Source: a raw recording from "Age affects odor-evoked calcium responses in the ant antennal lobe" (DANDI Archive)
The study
The authors image calcium in the antennal lobe of living clonal raider ants (Ooceraea biroi) given general odorants, alarm pheromones or paraffin oil solvent, and ask whether odour coding differs between ants about two weeks and about two months old.

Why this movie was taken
It is one of many recordings across ants, ages, odours and two concentrations (3% and 48%), and was not chosen for what it shows. This is a 15-day-old worker given 3% 4-methyl-3-heptanol, an alarm pheromone. GCaMP6s in Orco-positive olfactory sensory axons reports calcium in the glomeruli (two-photon). Right lobe; up is lateral, right is anterior, though the picture may be rotated or mirrored. Top row: mean of 4 planes 25-70 µm deep; bottom row: mean of 4 planes 85-130 µm deep. Left: fluorescence. Right: change from the mean of the first 3 volumes (dark grey none, brighter a rise, black a fall). There are 40 volumes, 1.21 s apart, 0 to 47.18 s; odour triggered 2.4-7.4 s. Pixels 0.385 µm. Only 8 of 33 planes are used, so some glomeruli are missed. Planes are aligned in x and y only; depth shifts can cause flicker or mottling, and bleaching slow dimming.

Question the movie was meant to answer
Does calcium in the glomeruli change around the odour, and if so where, when and in which direction?

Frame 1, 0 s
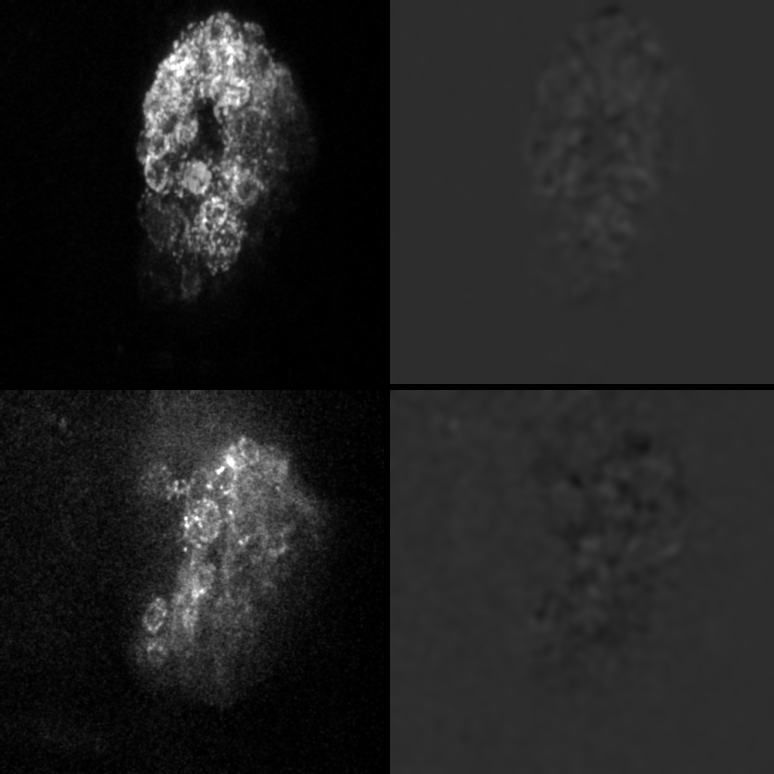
The antennal lobe is the ant's first olfactory relay. Odorants bind receptor–Orco channels on antennal sensory neurons, and the depolarised axons fire and admit calcium at their terminals, where they release transmitter onto projection neurons and local interneurons. In insects generally, neurons sharing a receptor converge on one glomerulus, so an odour's identity can be read from which glomeruli respond. Clonal raider ants have about 500, and earlier work in this species found that alarm pheromones activate only a few. The pulse of 4-methyl-3-heptanol will test which sampled glomeruli are engaged here, and how calcium recovers afterwards.

At this moment the axons are at rest, before odour. The superficial glomeruli are packed around a core with little GCaMP6s, probably non-glomerular neuropil or tracts lacking Orco terminals. Several glomeruli appear as speckled rims around dimmer centres, suggesting that terminals concentrate in the outer shell. Fewer deep glomeruli are resolved, some against diffuse signal that may be axon bundles or scattered light. Brightness differences here mix reporter expression, axon density, depth and resting calcium, so a bright glomerulus is not necessarily an active one. The change maps show only faint mottling, with no glomerulus standing out; because this volume belongs to the baseline, that is expected.

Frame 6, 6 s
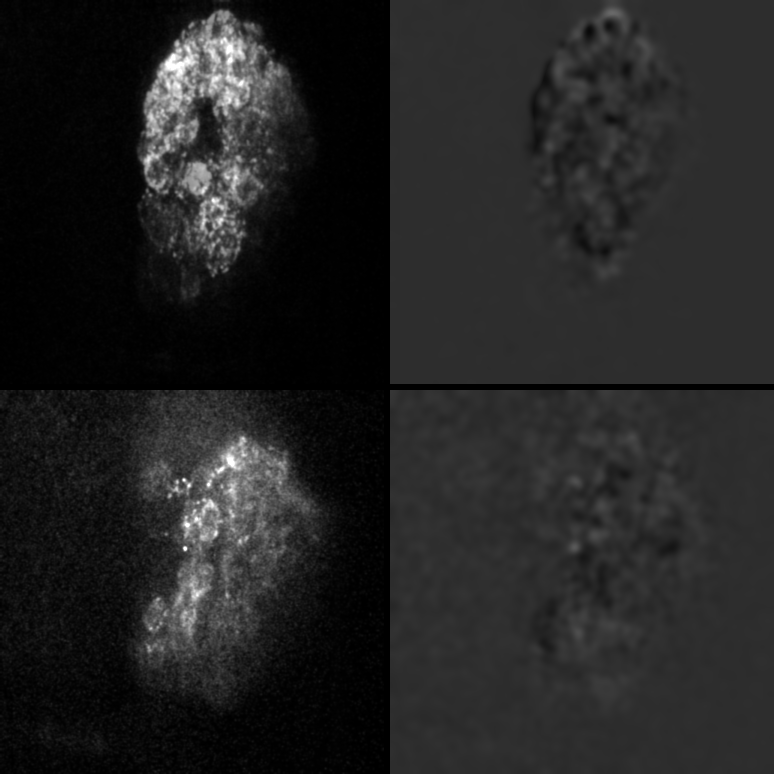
About 3.6 s into the odour pulse, the sampled sensory terminals show no strong calcium rise. No glomerulus brightens clearly at either depth; only the medial tip of the deep lobe lifts, by about 6% at 6 s, beyond its earlier scatter of about 1% but too little to trust from one volume. The superficial medial glomeruli darken at about 5 s and partly recover by 6 s, but they had flickered similarly before odour could act. This is therefore not good evidence that the axons were inhibited. Paired light and dark edges along the lobe, and glomerular rims that blur or change shape, fit the brain moving slightly through the focal planes.

The axons' resting calcium thus appears largely unchanged so far. In another recording of this ant, 3-hexanone at the same strength had already raised the deep glomeruli by 4.8 s, so slow GCaMP6s alone does not explain the wait. The alarm pheromone may reach the antenna or its receptors more slowly, or drive them only weakly at 3%; responsive glomeruli may also lie in the planes left out. The lobe as a whole cannot be called unresponsive.

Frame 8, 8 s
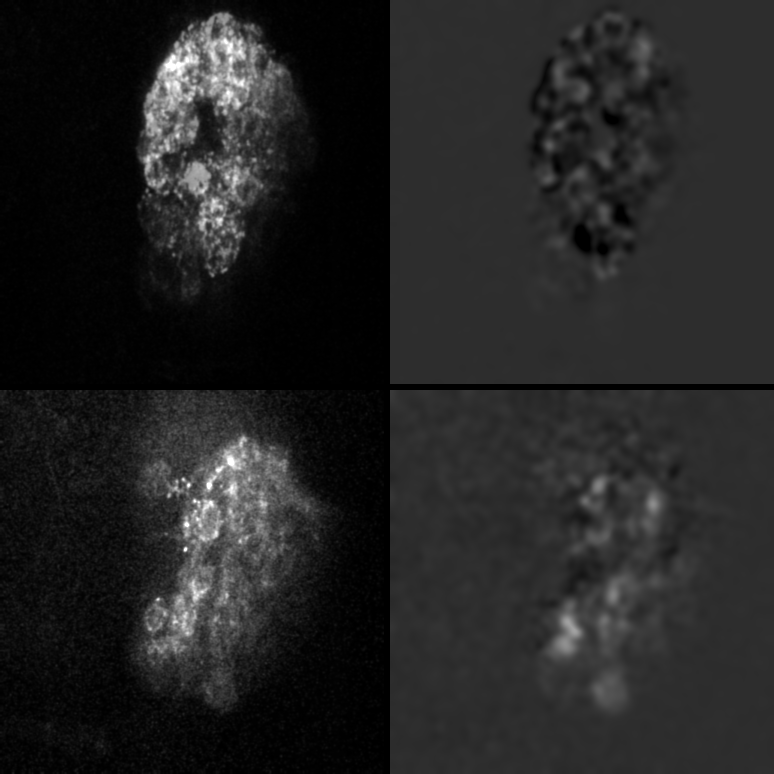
The sensory axons of several deep glomeruli now appear to take up calcium. At the lobe's medial tip, a round patch about 14 µm across rises about 15% at 7 s and 22% at 8 s, about a second after the valve should have closed, and a round glomerulus shows there in the fluorescence. A stronger patch beside the ring-shaped posteromedial glomerulus reaches about 29% by 8 s, and others appear laterally and along the lobe's axis. Nearly a tenth of the deep lobe is now more than 20% above baseline and none is that far below, so this is a net gain rather than an even exchange of light and dark. A few receptor types responding to the pheromone would fit, the delay reflecting odour travel or slow build-up of calcium.

The brain also moves at this moment. Superficial glomeruli become mottled together, with strongly dark spots medially, as expected if it shifted in depth; I would not call those falls inhibition, and the shift may distort the deep patches. A smooth decay of the deep patches, independent of the mottling, would favour calcium.

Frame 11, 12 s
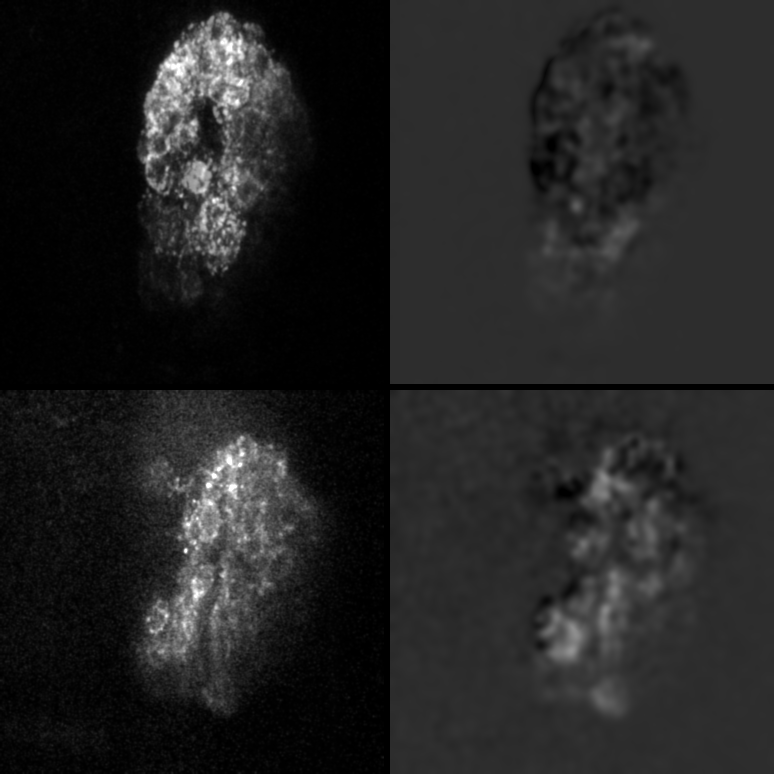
Calcium in the deep sensory terminals appears to reach its peak, 2–5 s after the pulse. The posteromedial patch stands about 32–36% above baseline, the lateral patch reaches about 36% at 10 s, and the medial tip holds near 20%. Meanwhile the superficial mottling of 7–8 s subsides and glomerular outlines there return close to their resting pattern, so the deep rise outlasts the shift that accompanied its onset. The ring-shaped glomerulus beside the strongest patch also keeps its outline, as it should if its neighbour gained calcium. In another recording of this ant with the same odour, overlapping deep places brightened, most at 12–13 s, which supports an odour response over chance movement.

The terminals stay active or loaded after the valve closes, probably because odour lingers and calcium and GCaMP6s signal fall slowly. Movement still adds to the picture: some new streaks are probably axon bundles, and a few dark borders appear by 12 s. Superficial glomeruli dim by about 4%, most along the posterior edge, which bleaching and movement explain better than inhibition. Their medial dark spots of 8 s largely disappear by 10 s, so those were not sustained inhibition.

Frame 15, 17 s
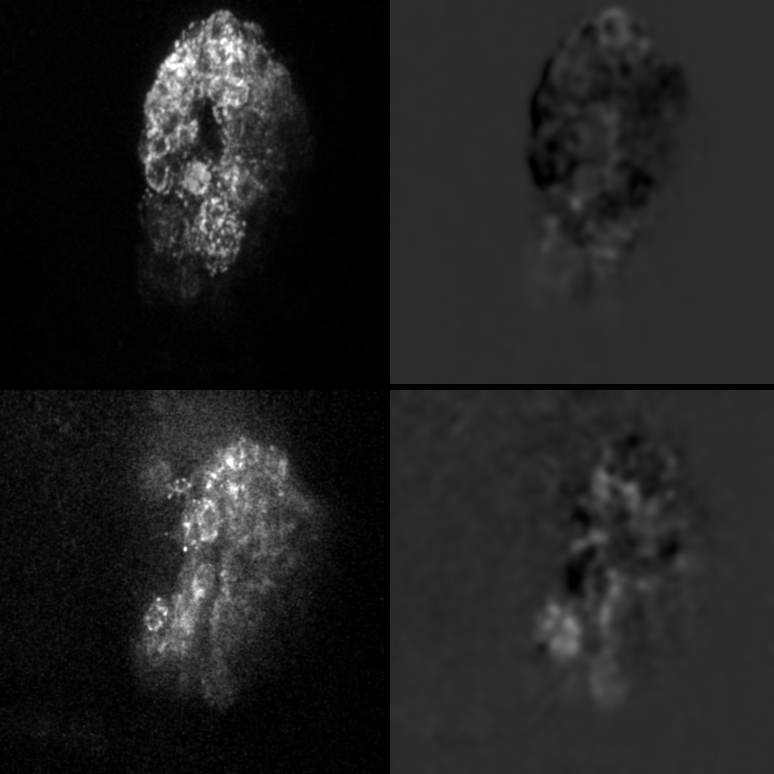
Calcium in the deep sensory terminals has begun to fall, 5–10 s after the pulse, and no new response appears. The posteromedial patch holds near 35% until about 15 s and is about 26% at 17 s; the medial tip goes from 20% to 14%, and the lateral and axial patches decline with them. A shared, gradual fall from several separate places is what clearance from terminals would give. The slowness is no objection: in this ant's recording with 3-hexanone, an unmistakable response took about 15 s to halve, so lingering odour, continued firing or slow reporter recovery can sustain a signal this long.

Movement is not absent. The tissue just lateral to the posteromedial patch darkens at 16–17 s, which neither a rise nor its recovery predicts and which probably reflects a slightly different depth. Superficial glomeruli are about 6% dim, most along the posterior edge, with mottling that changes between volumes; this supports movement with bleaching rather than inhibition.

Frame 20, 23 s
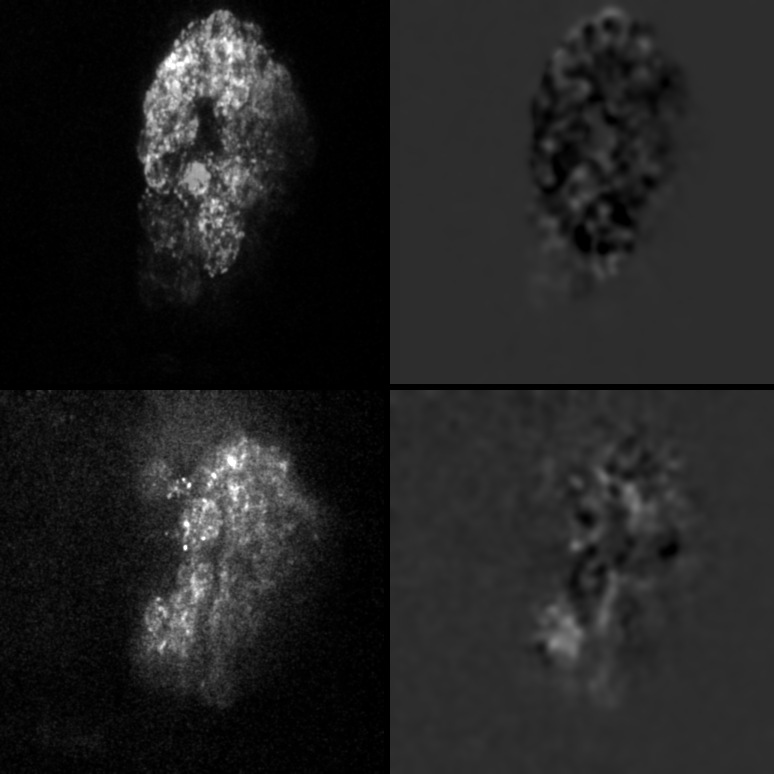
Calcium in the deep sensory terminals keeps declining slowly, now 10–16 s after the pulse. Together the raised patches fall from about 21% at 18 s to 17% at 23 s; the posteromedial one dips to 24% at 19 s, recovers to 27% and remains the strongest. The medial tip flickers between about 15% and 9% and is faint at 23 s. Slow decline with small volume-to-volume wobble fits clearing calcium sampled in a brain that moves a little. The tissue lateral to the posteromedial patch also lightens at 19 s and darkens again, part of the same wobble.

At 22–23 s the superficial glomeruli become mottled together, most strongly medially, while their rims blur, much as at 8 s. With no odour being delivered, this recurrence points to brain movement rather than widespread inhibition of the axons. The deep patches do not brighten again with it, so this kind of movement alone does not recreate the rise of 7–12 s.

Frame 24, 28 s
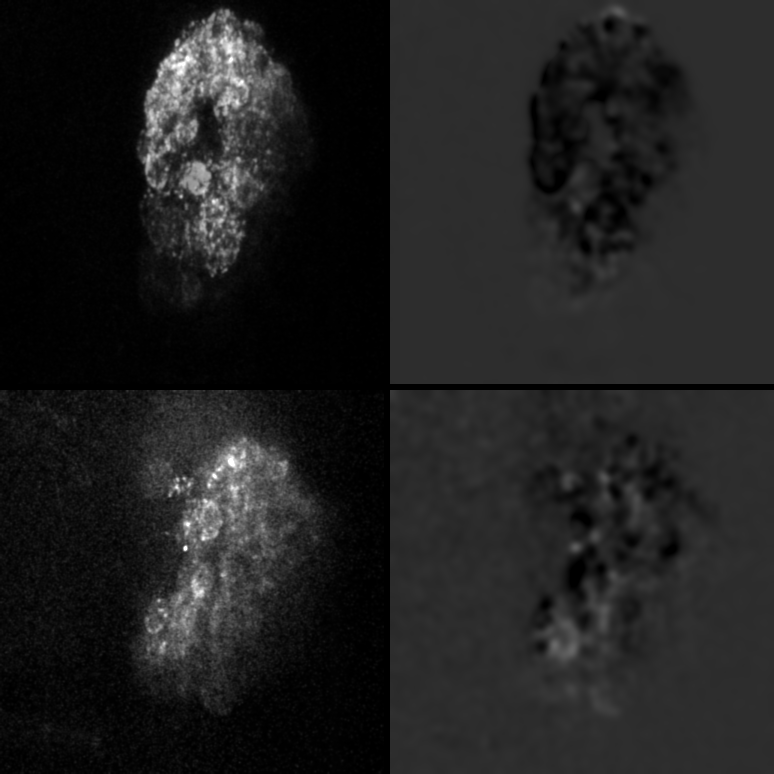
Calcium in the deep sensory terminals falls further, 16–21 s after the pulse. The posteromedial patch drops most between 24 and 25 s, then holds about 13–14% above baseline to 28 s, while the lateral patch is back at baseline and the medial tip is only a few per cent up. Measured against the less responsive tissue around them, the raised patches decline from about 18% to 13%, a smoother course than the patches alone show. The sudden step at 25 s is therefore partly a dimming shared with their surroundings.

Dark borders form along the posterior and lateral sides of the posteromedial patch, and the ring-shaped glomerulus beside it shows a smaller, altered outline, so the planes are probably cutting these glomeruli at a slightly different depth as the response fades. Among the superficial glomeruli, the medial mottling eases by 28 s as outlines around the core sharpen, while the posterior edge darkens into a continuous band. That exchange favours movement, with probable bleaching beneath the general dimness. Late inhibition of the posterior axons cannot be excluded, but nothing ties it to the pheromone.

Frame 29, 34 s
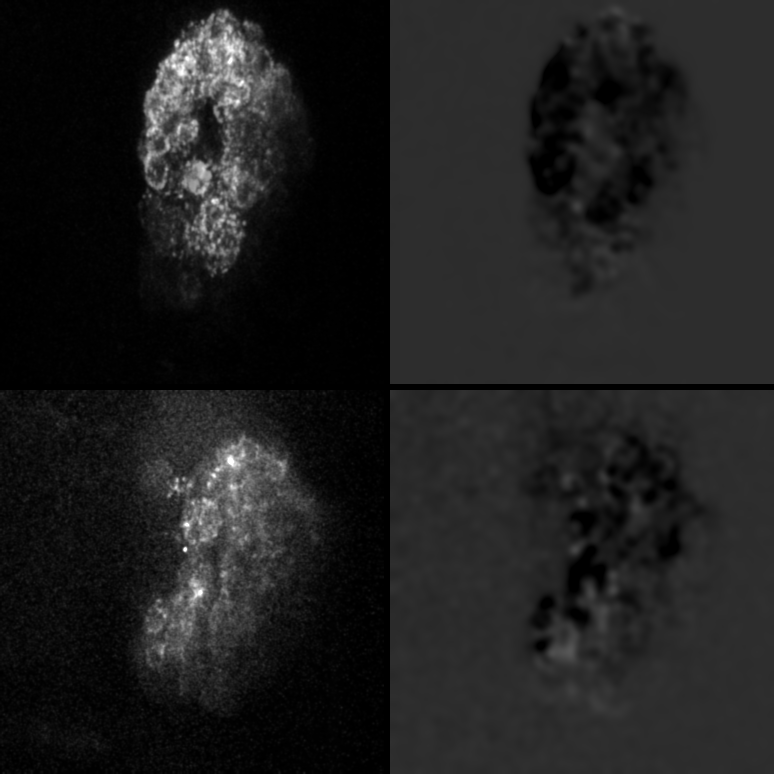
Calcium in the deep sensory terminals approaches its resting level, 21–27 s after the pulse. The posteromedial patch holds near 12–15% at 29–31 s and is about 2% above baseline at 34 s, though it still stands out against tissue around it that has dimmed. Dark borders deepen and tissue farther lateral dims too, so bleaching and some depth change now add to the clearance.

Superficial glomeruli become strongly mottled together at 30–31 s, largely recover at 33 s, then darken mainly along the posterior edge at 34 s. That edge had broken into spots in between, which weakens the late inhibition I left open at 28 s. At 34 s the posterior glomeruli show clear rims around dim centres, so the planes are probably cutting through their terminal-poor cores where they had sampled more of the shell. This third bout of shared mottling, after those near 8 and 22 s, suggests recurrent brain movement, perhaps from muscle activity or haemolymph pumping. It leaves the deep decline almost undisturbed.

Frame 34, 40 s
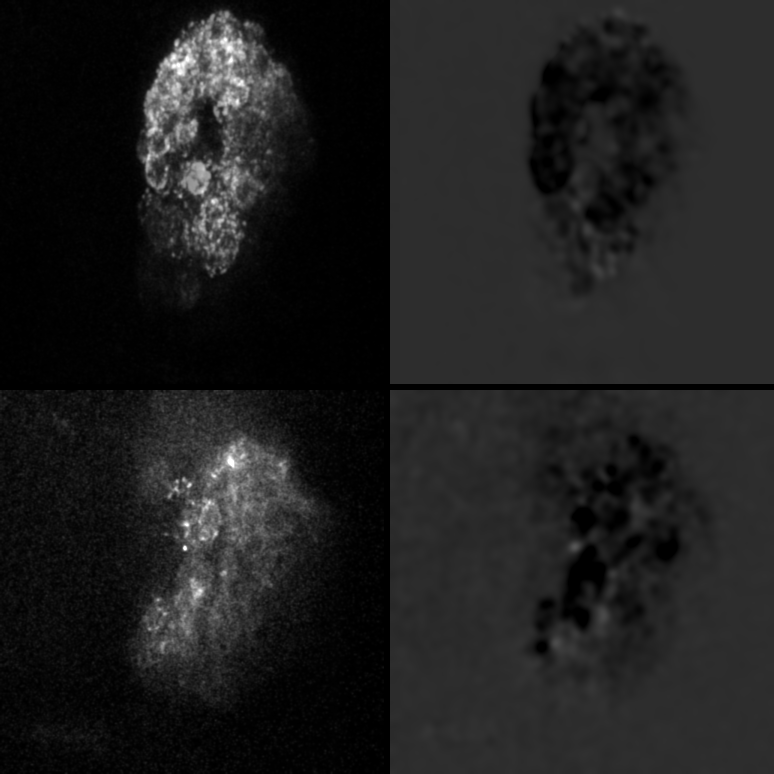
The deep sensory terminals are now close to rest, 28–33 s after the pulse. The posteromedial patch, a few per cent above baseline at 35–38 s, is slightly below it by 40 s and diffuse, and it stands out only because tissue around it has dimmed by about 10%. The calcium rise has therefore largely cleared, and what follows is mostly dimming. The tissue just lateral stays dark, and a glomerulus on the posterior side changes from a filled, speckled profile at 36 s to a thin oval rim, fitting a different cut through its shell, with bleaching contributing.

Superficial glomeruli become mottled together at 35–36 s, ease from 38 s, and by 40 s the darkening again lies mainly along the posterior edge. This is a fourth bout, and the lobe seems to move between much the same two states, as expected of a brain shifting back and forth in depth rather than axons being repeatedly inhibited. The bouts are unevenly spaced, which probably suits intermittent muscle movement better than a regular pump.

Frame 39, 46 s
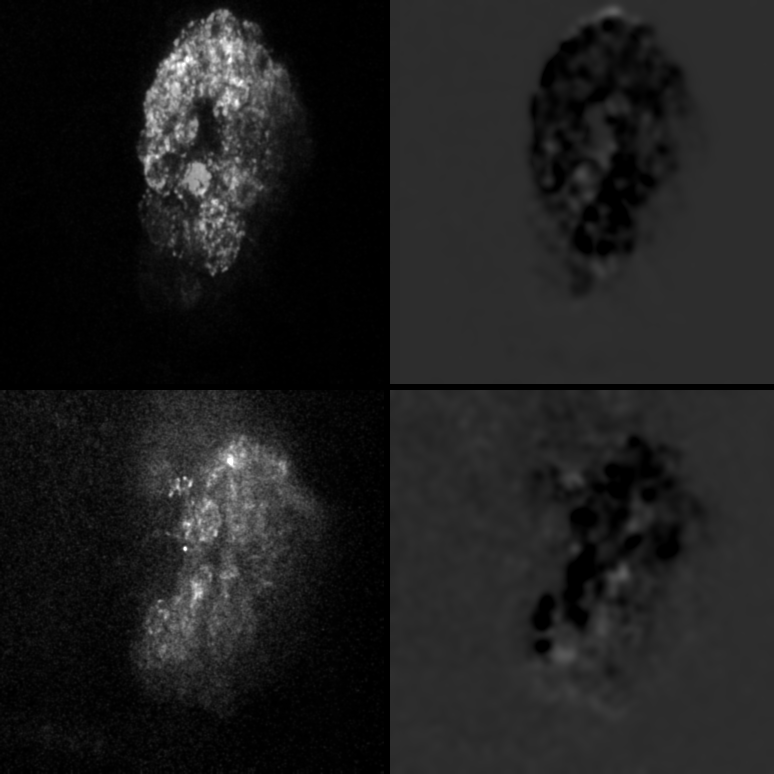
The deep sensory terminals are back at rest, 33–39 s after the pulse, and no new response appears. Superficial glomeruli become mottled together at 41 s, ease at 42 s, darken at 44 s, largely recover at 45 s and darken most strongly at 46 s, especially medially. GCaMP6s is too slow for terminals across the lobe to lose and regain calcium between successive volumes, so this is brain movement. My description of separate bouts was too tidy.

The deep dark areas keep their places, suggesting a lasting depth drift with probable bleaching. By 46 s the posterior oval glomerulus looks filled and speckled again, so its thin rim at 40 s was probably another cut through its shell.

Overall, 3% 4-methyl-3-heptanol most likely raised calcium modestly in a subset of deep glomeruli: from 7–8 s, most at about 10–12 s, and falling by half about 15 s later. That slow course matches this ant's response to 3-hexanone, and similar deep places rose in a second trial with the pheromone. No superficial glomerulus responded convincingly, and others may lie in the unsampled planes.

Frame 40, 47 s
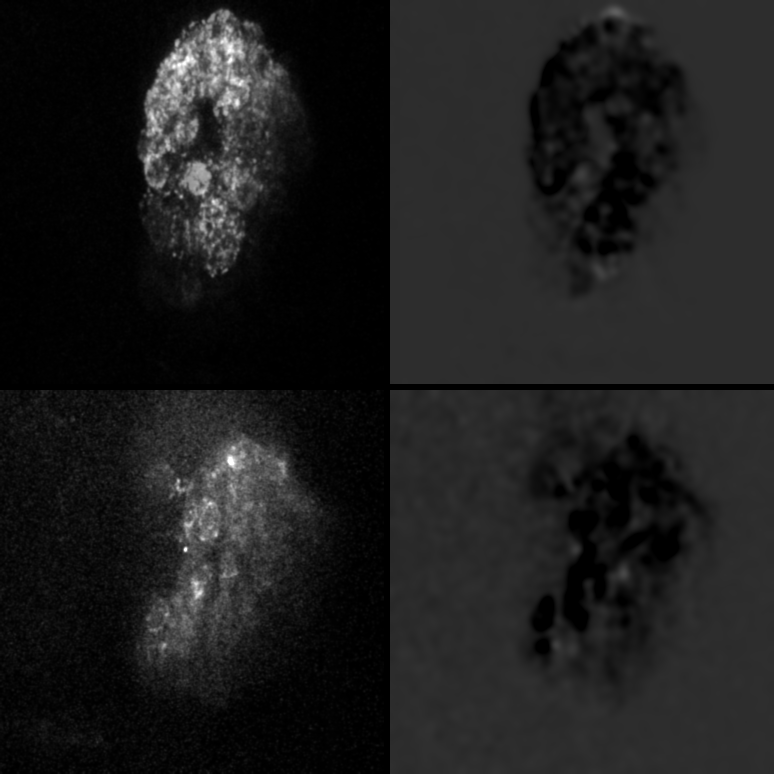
The sensory axons show no odour-linked calcium change in this last volume, about 40 s after the pulse. Within 1.2 s the posterior oval glomerulus in the deep planes goes from a filled, speckled profile back to a thin rim, as it did at 40 s, while the deep dark areas spread and join and most light patches between them fade; tissue more than 20% below baseline grows from about 18% to 28% of the deep lobe. Bleaching is too gradual to do this, and simultaneous calcium loss from so many terminals is unlikely, so the brain has probably shifted in depth once more and the planes cut through terminal-poor cores. The deep darkening is therefore not just the lasting drift I inferred at 46 s; a faster shift adds to it.

Superficial glomeruli hardly change from 46 s and remain about 15% dim, with the posterior band and medial spots still dark, so this last shift is felt mainly in the deep planes. It does not touch the earlier conclusion: a modest deep calcium rise after the pheromone had already cleared.

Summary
In this relay, odorants open receptor–Orco channels on antennal sensory neurons, and firing admits calcium at their terminals in the antennal lobe. In insects generally, neurons sharing a receptor converge on one glomerulus, so the set of active glomeruli represents the odour. GCaMP6s reports the sensory input here, not the output of projection neurons.

The terminals were at rest at 0 s and showed at most a faint rise at the deep medial tip by 6 s. Deep patches at the medial tip, posteromedially, laterally and along the lobe's axis then rose together at 7–8 s, averaged about 30% above baseline near 11 s, fell by half about 15 s later and had largely cleared by 40 s. Superficial glomeruli repeatedly became mottled together, near 8, 22–23, 30–31 and 35–36 s, and often between 41 and 47 s, as their outlines changed; that is brain movement in depth. Bleaching, with some lasting depth change, probably explains the slow dimming to about 15% below baseline.

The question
Most likely yes: calcium rose modestly in a subset of deep glomeruli, starting about 4–6 s after the trigger and outlasting the 2.4–7.4 s pulse. It was a net rise, at first without matching falls; it did not follow the superficial movement; and overlapping deep places rose in a second trial of this ant with the same odour. Its slow decay matches this ant's much larger response to 3-hexanone, which also covers these places, so they are not specific to the pheromone. The rise is small and partly mixed with movement, no solvent trial was compared, and responses varied: of two other ants given this odour, one gave a strong delayed deep rise and one gave none that was convincing. No superficial glomerulus responded convincingly, the late darkening is not good evidence of inhibition, and only 8 of 33 planes were seen.

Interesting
1. The pheromone response starts about 2–4 s later than this ant's response to 3-hexanone, which is clear by 4.8 s. The alcohol may travel or desorb more slowly, or drive its receptors weakly. I am fairly confident of the delay, not of its cause. Measuring odour arrival at the antenna, and higher doses, would separate these.

2. Several deep glomeruli, including the posterior oval one, show terminals in a shell around a dim centre. Sensory input may enter peripherally, leaving the core for other neurons. I am fairly confident of the shell, less so of its function. High-resolution stacks with labelled projection neurons and local interneurons, or electron microscopy, could test this.

3. The first strong movement falls near the end of the odour pulse, so the pheromone might trigger muscle activity; another ant given it also moved at 6–7 s. Confidence is low: weaker flicker came earlier, and bouts recurred without odour. Filming the body during repeated pheromone and solvent trials, with depth tracking, would test it.

